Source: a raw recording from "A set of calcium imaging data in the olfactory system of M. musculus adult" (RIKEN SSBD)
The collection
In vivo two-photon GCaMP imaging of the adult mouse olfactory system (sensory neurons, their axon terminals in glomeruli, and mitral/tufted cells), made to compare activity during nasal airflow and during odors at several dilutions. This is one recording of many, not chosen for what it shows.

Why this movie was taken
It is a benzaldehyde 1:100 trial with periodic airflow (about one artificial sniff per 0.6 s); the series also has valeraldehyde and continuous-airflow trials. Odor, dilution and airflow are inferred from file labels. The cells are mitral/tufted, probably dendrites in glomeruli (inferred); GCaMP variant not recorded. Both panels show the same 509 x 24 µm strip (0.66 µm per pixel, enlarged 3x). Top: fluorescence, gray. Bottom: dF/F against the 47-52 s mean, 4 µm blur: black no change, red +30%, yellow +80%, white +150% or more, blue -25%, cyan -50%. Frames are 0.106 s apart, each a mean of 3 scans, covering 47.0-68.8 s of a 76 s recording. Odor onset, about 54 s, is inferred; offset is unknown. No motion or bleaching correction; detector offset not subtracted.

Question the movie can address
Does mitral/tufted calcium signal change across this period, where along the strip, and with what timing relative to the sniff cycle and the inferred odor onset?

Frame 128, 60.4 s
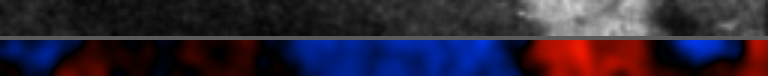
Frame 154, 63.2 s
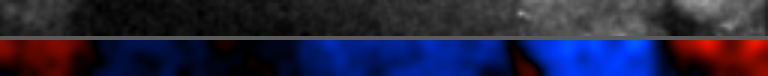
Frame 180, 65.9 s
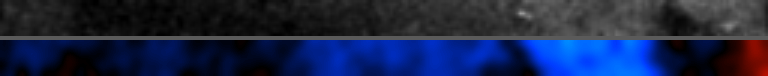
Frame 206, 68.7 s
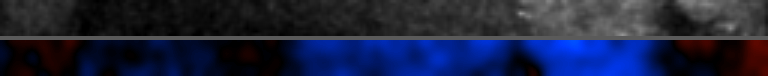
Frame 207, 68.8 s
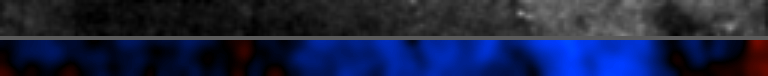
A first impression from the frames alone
Airflow coupling is almost abolished in one glomerulus after the odor response, while others still follow the same sniffs. Seen: before odor this glomerulus has the largest sniff-locked swing (about 17%). From about 61 s it sits 20-33% below baseline with a 1-3% remnant until the movie ends. The far end and the neighbour's core still pulse fully, so the airflow continues. Known: sensory adaptation, presynaptic inhibition, interneuron inhibition and after-hyperpolarization can each reduce a mitral/tufted response. Inference: after odor, one input channel is selectively disconnected from the mechanical/airflow drive. The silence starts at the likely odor offset, not at the response peak, so simple adaptation during odor is not an obvious explanation.

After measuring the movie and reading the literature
Odor leaves one glomerulus deaf to airflow
In one recording, after a benzaldehyde puff of about six seconds, a glomerulus in a mouse's smell center that had pulsed with every artificial sniff almost stopped pulsing until the movie ended eight seconds later, while two of five measured regions kept following the sniffs; in two valeraldehyde recordings the same glomerulus also fell nearly silent but had largely recovered by then.

What cannot be tested comes first: the data hold no sensory-terminal imaging, drug or nerve stimulation, so the cause is inference, and the benzaldehyde result rests on one periodic-airflow trial of one glomerulus.

Mitral/tufted dendrites (inferred) in this strip pulse with airflow before any odor. The brightest glomerulus, D, pulsed most strongly in absolute terms, about 53% peak to peak of its baseline fluorescence. After about six seconds of benzaldehyde its pulse fell to 8% of its former amplitude until the excerpt ended, barely above a noise estimate, with the mean 40% down. All 5 sub-blocks of D show this, and irregular fluctuation is lost too. Two of five regions kept 92% and 117% of their pulse, so airflow continued; three of five lost coupling, two from a weak start. Small lateral shifts, frame averaging and display scaling cannot explain a loss confined to some regions. Display clipping affects odor peaks, not the dim period afterwards.

The reader argued that silence begins at odor offset and so is not simple adaptation. The pixels say otherwise: D's response failed during the odor, turning from one burst per sniff to about 0.5 Hz, and C's response collapsed about three seconds before offset.

In 2 of 2 valeraldehyde periodic trials D was also nearly silenced just after odor, then regained 90% and 83% of its coupling in the last 2.7 s. Early loss is thus a general after-effect in this glomerulus, 3 of 3 trials; failure to recover is 1 of 1 benzaldehyde against 0 of 2 valeraldehyde. Valeraldehyde gave the larger mean response, which argues against silence proportional to mitral/tufted firing. But peaks are clipped, C's peak was larger for benzaldehyde, and D's early undershoot was deeper after valeraldehyde, so firing history is not excluded. With continuous airflow, benzaldehyde left D almost unchanged and C raised.

The best explanation, at about 50%, is adaptation or silencing in the sensory neurons feeding D. Established work offers the route: shared cAMP signaling for odor and airflow (PMC7198493, a check, although silencing there needed loss of OMP) and peripheral habituation (PMC4585128, a check, the nearest known result). Inhibition in the bulb is a serious rival, since region A lost coupling during valeraldehyde without sustained excitation and recovered quickly.

'Selectively disconnected' is fair as description of D in this trial; the site is not shown. The likely source paper could not be read. I found no opened report of airflow coupling lost for seconds after a brief odor, so I treat this as a new case of known adaptation whose odor-dependent duration needs repeats.

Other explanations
1. Inhibition in the bulb (periglomerular or granule cells, including presynaptic GABA-B), about 33%. For: it can be glomerulus-specific. E falls 14% during benzaldehyde and rises 20% in 158. In 158 region A loses coupling during valeraldehyde without sustained excitation (69% to 11% peak to peak) and regains it within about 1-2 s. Against: D's loss outlasts odor by 8 s, longer after the weaker mean excitation. Untested: no interneuron or drug data.

2. Mitral/tufted after-hyperpolarization or calcium extrusion after strong firing, about 9%. For: the deepest early undershoot follows the stronger mean response. Against: the longest silence follows the weaker mean response; the peak is not rankable.

3. Lingering benzaldehyde holding receptors adapted, blocked or inhibited, about 5% as sole cause. For: the long duration; C stays raised after odor in 153; B and C are already weakly coupled before odor in 154, which by file number follows benzaldehyde trial 153. Against: A and E pulse fully; D itself was normally coupled before odor in 154 (27% amplitude against 30% in 158 and 159).

4. Motion, focus, bleaching, clipping or airflow stopping, under 3%. Against: A and E pulse normally, shifts are small, post-odor pixels are not clipped, and D is coupled in 158 and 159 (later by file number only).

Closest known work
Nearest: PMC4585128 (opened): mitral/tufted GCaMP2 glomerular odor responses fall after 30 s of odor and recover over minutes, with peripheral origin supported by intact nerve-evoked responses. Same: odor exposure lowers later glomerular responses. Left as new: the lost response here is to airflow alone, after about 6 s of odor, sniff by sniff, with an odor-dependent recovery (1 benzaldehyde against 2 valeraldehyde trials).

PMC7198493 (opened): mechanical and odor responses share cAMP; OMP-knockout neurons are silenced by repeated odor or mechanical puffs while control neurons keep firing. Same: a route to losing airflow response. Differs: knockout neurons in the epithelium, no mitral/tufted recording.

PMC7378796 (opened): sniff-locking of sensory and mitral/tufted neurons. Differs: no loss of locking after odor in the passages read.

PMC5719977 (opened): mitral cells adapt to continuous odor. Differs: no airflow-coupling test in passages read.

PMC6397952 (opened): concentration-step signals on single sniffs. Differs: not a long loss of airflow drive.

PMC5951802 (opened): glomerular habituation during prolonged odor. Differs: during odor, not airflow after it.

PMC13116878 (opened): basal activity depends partly on airflow. Differs: steady state.

PMC8369031 and PMC4672005 (opened): adaptation context. Lecoq 2009 (PMC6666444) and Patterson 2013 on an odor afterimage (PMC3761593) could not be opened, so a related after-odor suppression there is not excluded.

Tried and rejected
Whole-scene motion and global bleaching: rejected. Saturation: my first sampling (whole strip, every tenth frame) missed clipping that reaches 23% of D's pixels in one odor frame; it weakens peak comparisons, not the post-odor loss. Averaging of 3 scans (0.106 s, about 5.7 frames per sniff) and gamma: cannot abolish the pulse in one region and spare it in A and E; loss of any rhythm, not only the locked one, was checked. Averaging over D's width: 5 of 5 sub-blocks agree. The excerpt ends at 68.8 s of 76 s, so later recovery is unknown. Airflow stopping: rejected. D alone affected: rejected, 3 of 5 regions. Abrupt silence at offset: rejected. Continuous-airflow movies as coupling tests: unusable. Benzaldehyde always silencing: not supported, C stays raised after odor in 153.

